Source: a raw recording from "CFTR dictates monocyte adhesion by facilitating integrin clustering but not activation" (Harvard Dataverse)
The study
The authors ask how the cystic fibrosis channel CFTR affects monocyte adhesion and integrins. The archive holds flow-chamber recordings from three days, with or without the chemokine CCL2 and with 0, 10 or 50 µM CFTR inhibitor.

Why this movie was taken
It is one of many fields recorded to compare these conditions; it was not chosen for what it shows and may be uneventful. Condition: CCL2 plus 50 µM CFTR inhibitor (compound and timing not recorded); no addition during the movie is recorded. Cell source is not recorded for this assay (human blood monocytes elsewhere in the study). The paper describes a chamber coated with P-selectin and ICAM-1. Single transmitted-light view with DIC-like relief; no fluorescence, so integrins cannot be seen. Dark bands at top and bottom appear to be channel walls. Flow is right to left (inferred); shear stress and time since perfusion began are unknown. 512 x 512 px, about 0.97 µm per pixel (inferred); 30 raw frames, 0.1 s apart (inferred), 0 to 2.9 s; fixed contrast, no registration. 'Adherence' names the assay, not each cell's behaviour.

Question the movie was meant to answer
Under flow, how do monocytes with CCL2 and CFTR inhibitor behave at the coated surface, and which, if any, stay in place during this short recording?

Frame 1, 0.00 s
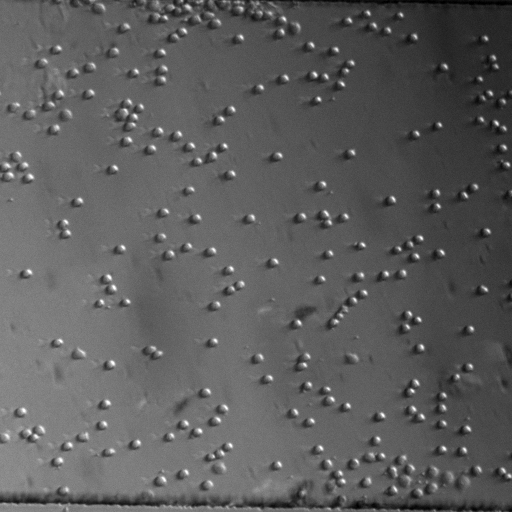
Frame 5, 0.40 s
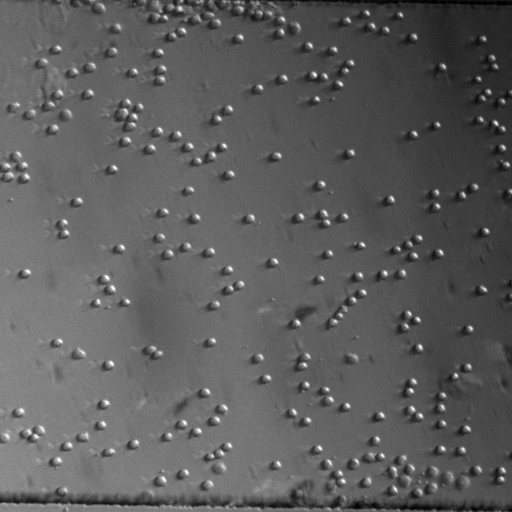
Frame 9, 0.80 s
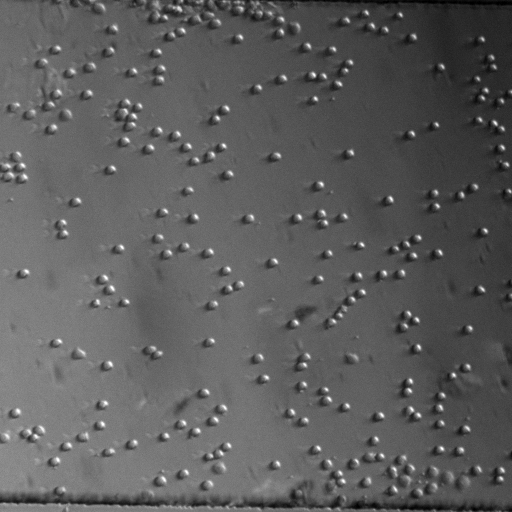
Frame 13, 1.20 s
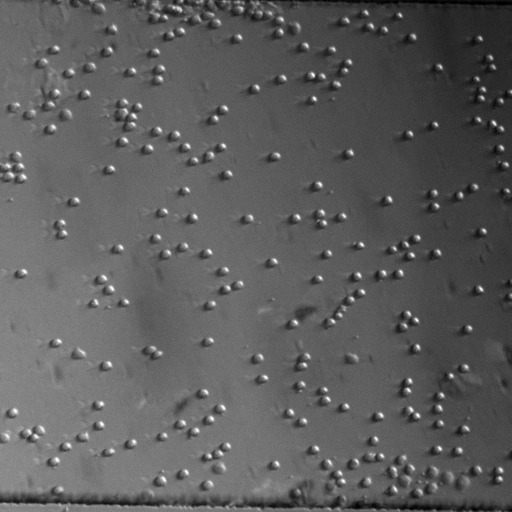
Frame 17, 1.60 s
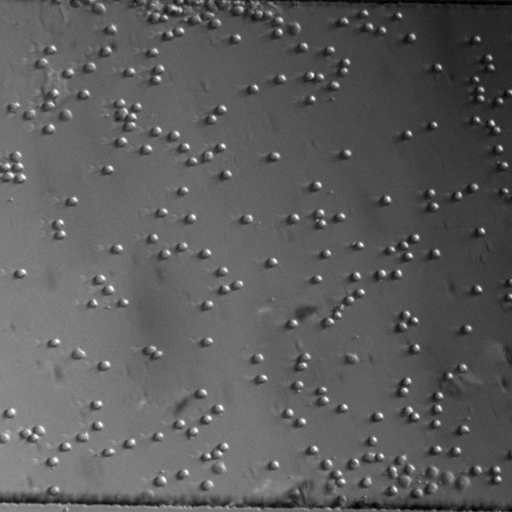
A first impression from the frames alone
CFTR inhibition leaves a minority of holding monocytes beside a creeping majority, suggesting partial rather than complete loss of arrest. Frames: roughly a quarter of the followed cells hold for 2.9 s while most creep, often side by side. The earlier comparison gave about nine in ten holding with CCL2 alone and about 6-7% with neither CCL2 nor inhibitor, so this field lies between the two. Inference: the inhibitor may remove arrest from some cells and spare others (for example cells differing in CCR2, CFTR or integrin density) rather than weaken every cell equally. A graded loss of grip with a threshold, or nonspecific stickers, could look the same. Normalised to the CCL2 effect, some arrest response would survive 50 µM inhibitor.

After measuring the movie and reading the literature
Held and rolling cells form two sharp groups
With a chemokine and a CFTR blocker, 44 of 200 cells in this flow-chamber film stay put while nearly all the others roll, but the held share is 24% and 87% in two more films of the same condition, so this film alone cannot show that the blocker spares a particular kind of cell.

What cannot be claimed comes first. The films cannot show that the inhibitor spares a kind of monocyte: that needs cells followed before and after arrest, markers, an image of the coating, β2 blockade and replicate days. One of the three inhibitor fields also speaks against a fixed spared fraction.

The observation itself holds. In the main field 44 of 200 cells stay in place and the rest creep by a median 8.2 px in 2.9 s, with 4 cells at 0.6-2 px; the count is 41-48 for any threshold from 0.3 to 2 px. References from the same day are 10/234 without CCL2 and 82/94 and 79/86 with CCL2 alone. Field 5 of the same condition repeats the split (41/169). Field 8 does not (99/114), and matches CCL2 alone. The held counts, 44, 41 and 99, span those without inhibitor; the number of rolling cells in view differs most. Time, shear and coating of each field are unrecorded.

Is it a split or a general loosening? Two displacement groups are favoured over one in fields 3 and 5, and the creepers are not consistently slower than cells without CCL2. That argues against a uniform weakening, but a graded grip with a stopping threshold remains possible.

What marks held cells? They are broader. Apparent radius separates them with AUC 0.94 in fields 3 and 5, and 24 of 25 and 22 of 22 held cells are broader than nearby creepers. The same difference, 0.80-0.92, occurs in the four other fields, including those without inhibitor, so it is a mark of holding and not of the drug. I infer that arrested cells flatten; a mixture of cell types would look the same, since no arrest is filmed. Held cells also share flow rows. This exceeds shuffling within radius classes, and at >30 px survives removal of the largest band in both fields. At >100 px it survives in field 5 but not in field 3. A patchy surface or stream history is my suggestion, untested. Wall shear and crowding do not explain it generally.

The source paper could not be read; its abstract already reports the adhesion defect. The nearest paper opened, PMC13685610, ties CFTR and the actin cortex to integrin clustering in CCL2-stimulated monocytes. What remains here is a per-cell description in six fields, and a warning that the choice of field moves the held fraction from 22% to 87% within one condition.

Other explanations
1. Inhibitor spares a cell-intrinsic class (the first reader's; ~10%). For: two states; held cells differ in breadth. Against: field 8; row grouping beyond radius; the same breadth difference occurs without inhibitor (AUC 0.81, 0.92) and without CCL2 (0.80, only 9 held cells), so breadth is not an inhibitor-specific mark.
2. Mixed preparation with small non-arresting cells (~12%). For: breadth separates the groups in all six fields; in fields 3 and 5, 1/48 and 0/38 cells below the creepers' median radius hold. Against: no marker; nearly all NA cells roll at radius 4.43, though focus may differ.
3. Graded grip with a stopping threshold (~15%). Two speed groups alone do not exclude it. Against: creepers are not consistently slower than NA (one field faster p=0.04, one slower p=0.01).
4. Contact or crowding alone (~3%). For: field 3 holders have 2.23 vs 1.45 neighbours within 25 px. Against: crowded NA cells 0/51 hold; the row effect persists in isolated cells.
5. Low wall shear. For: 30/44 holders in field 3 lie near a wall. Against: 36/41 in field 5 lie in the interior; creeper speed does not vary with wall distance.
6. Nonspecific holding: about 4% in one NA field; not subtractable without β2 blockade.

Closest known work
Nearest opened: PMC13685610 (passages read), same topic and citing the source study: CFTR and the actin cortex are needed for CCL2-induced β2 integrin clustering and adhesion. Left over here: the two-group displacement under inhibitor, its field-to-field spread, and held cells' breadth and row grouping; no such analysis appeared in the passages read.
PMC3656870 (opened, passages): MCP-1/CCL2-stimulated THP-1 on VCAM-1 by AFM; two populations of integrin complexes and tether units of arrest. Shares discrete arrest; differs in ligand, method and no CFTR.
PMC3110418 (search excerpt only): rolling on patterned receptors; substrate pattern shapes rolling, without chemokine.
PMC12072236 (search excerpt only): CFTR inhibitors block only partially in some epithelia; different cells.
The source, PMC11760921, was tried and is not available.

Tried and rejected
Stage drift and splices: rejected (holders at ~0.02 px beside movers, constant frame difference). Projection or averaging: none used; raw frames only, high-pass filtered for tracking. Excerpting could matter: 2.9 s cannot separate a permanent arrest from a long pause, and the fields opened are a sample of those recorded. Motion blur could not broaden the still cells.
Measurements against my reading: field 3 row effect at >100 px lost without its largest band (AUC 0.54, p=0.27); CCL2-only fields show no row prediction (0.36, 0.42) and field 8 only weakly (0.65, p=0.05), with few creepers; NA shows none (0.55, p=0.27; 10 holders); relief does not differ clearly in field 8 (p=0.10). Row shuffles treat cells as independent, and clumps make p values too small.
Rejected: first NCC-only detector (fired on noise). The folder 'other6' was on disk though I had not opened it; not used. Thresholds were chosen after seeing the images.

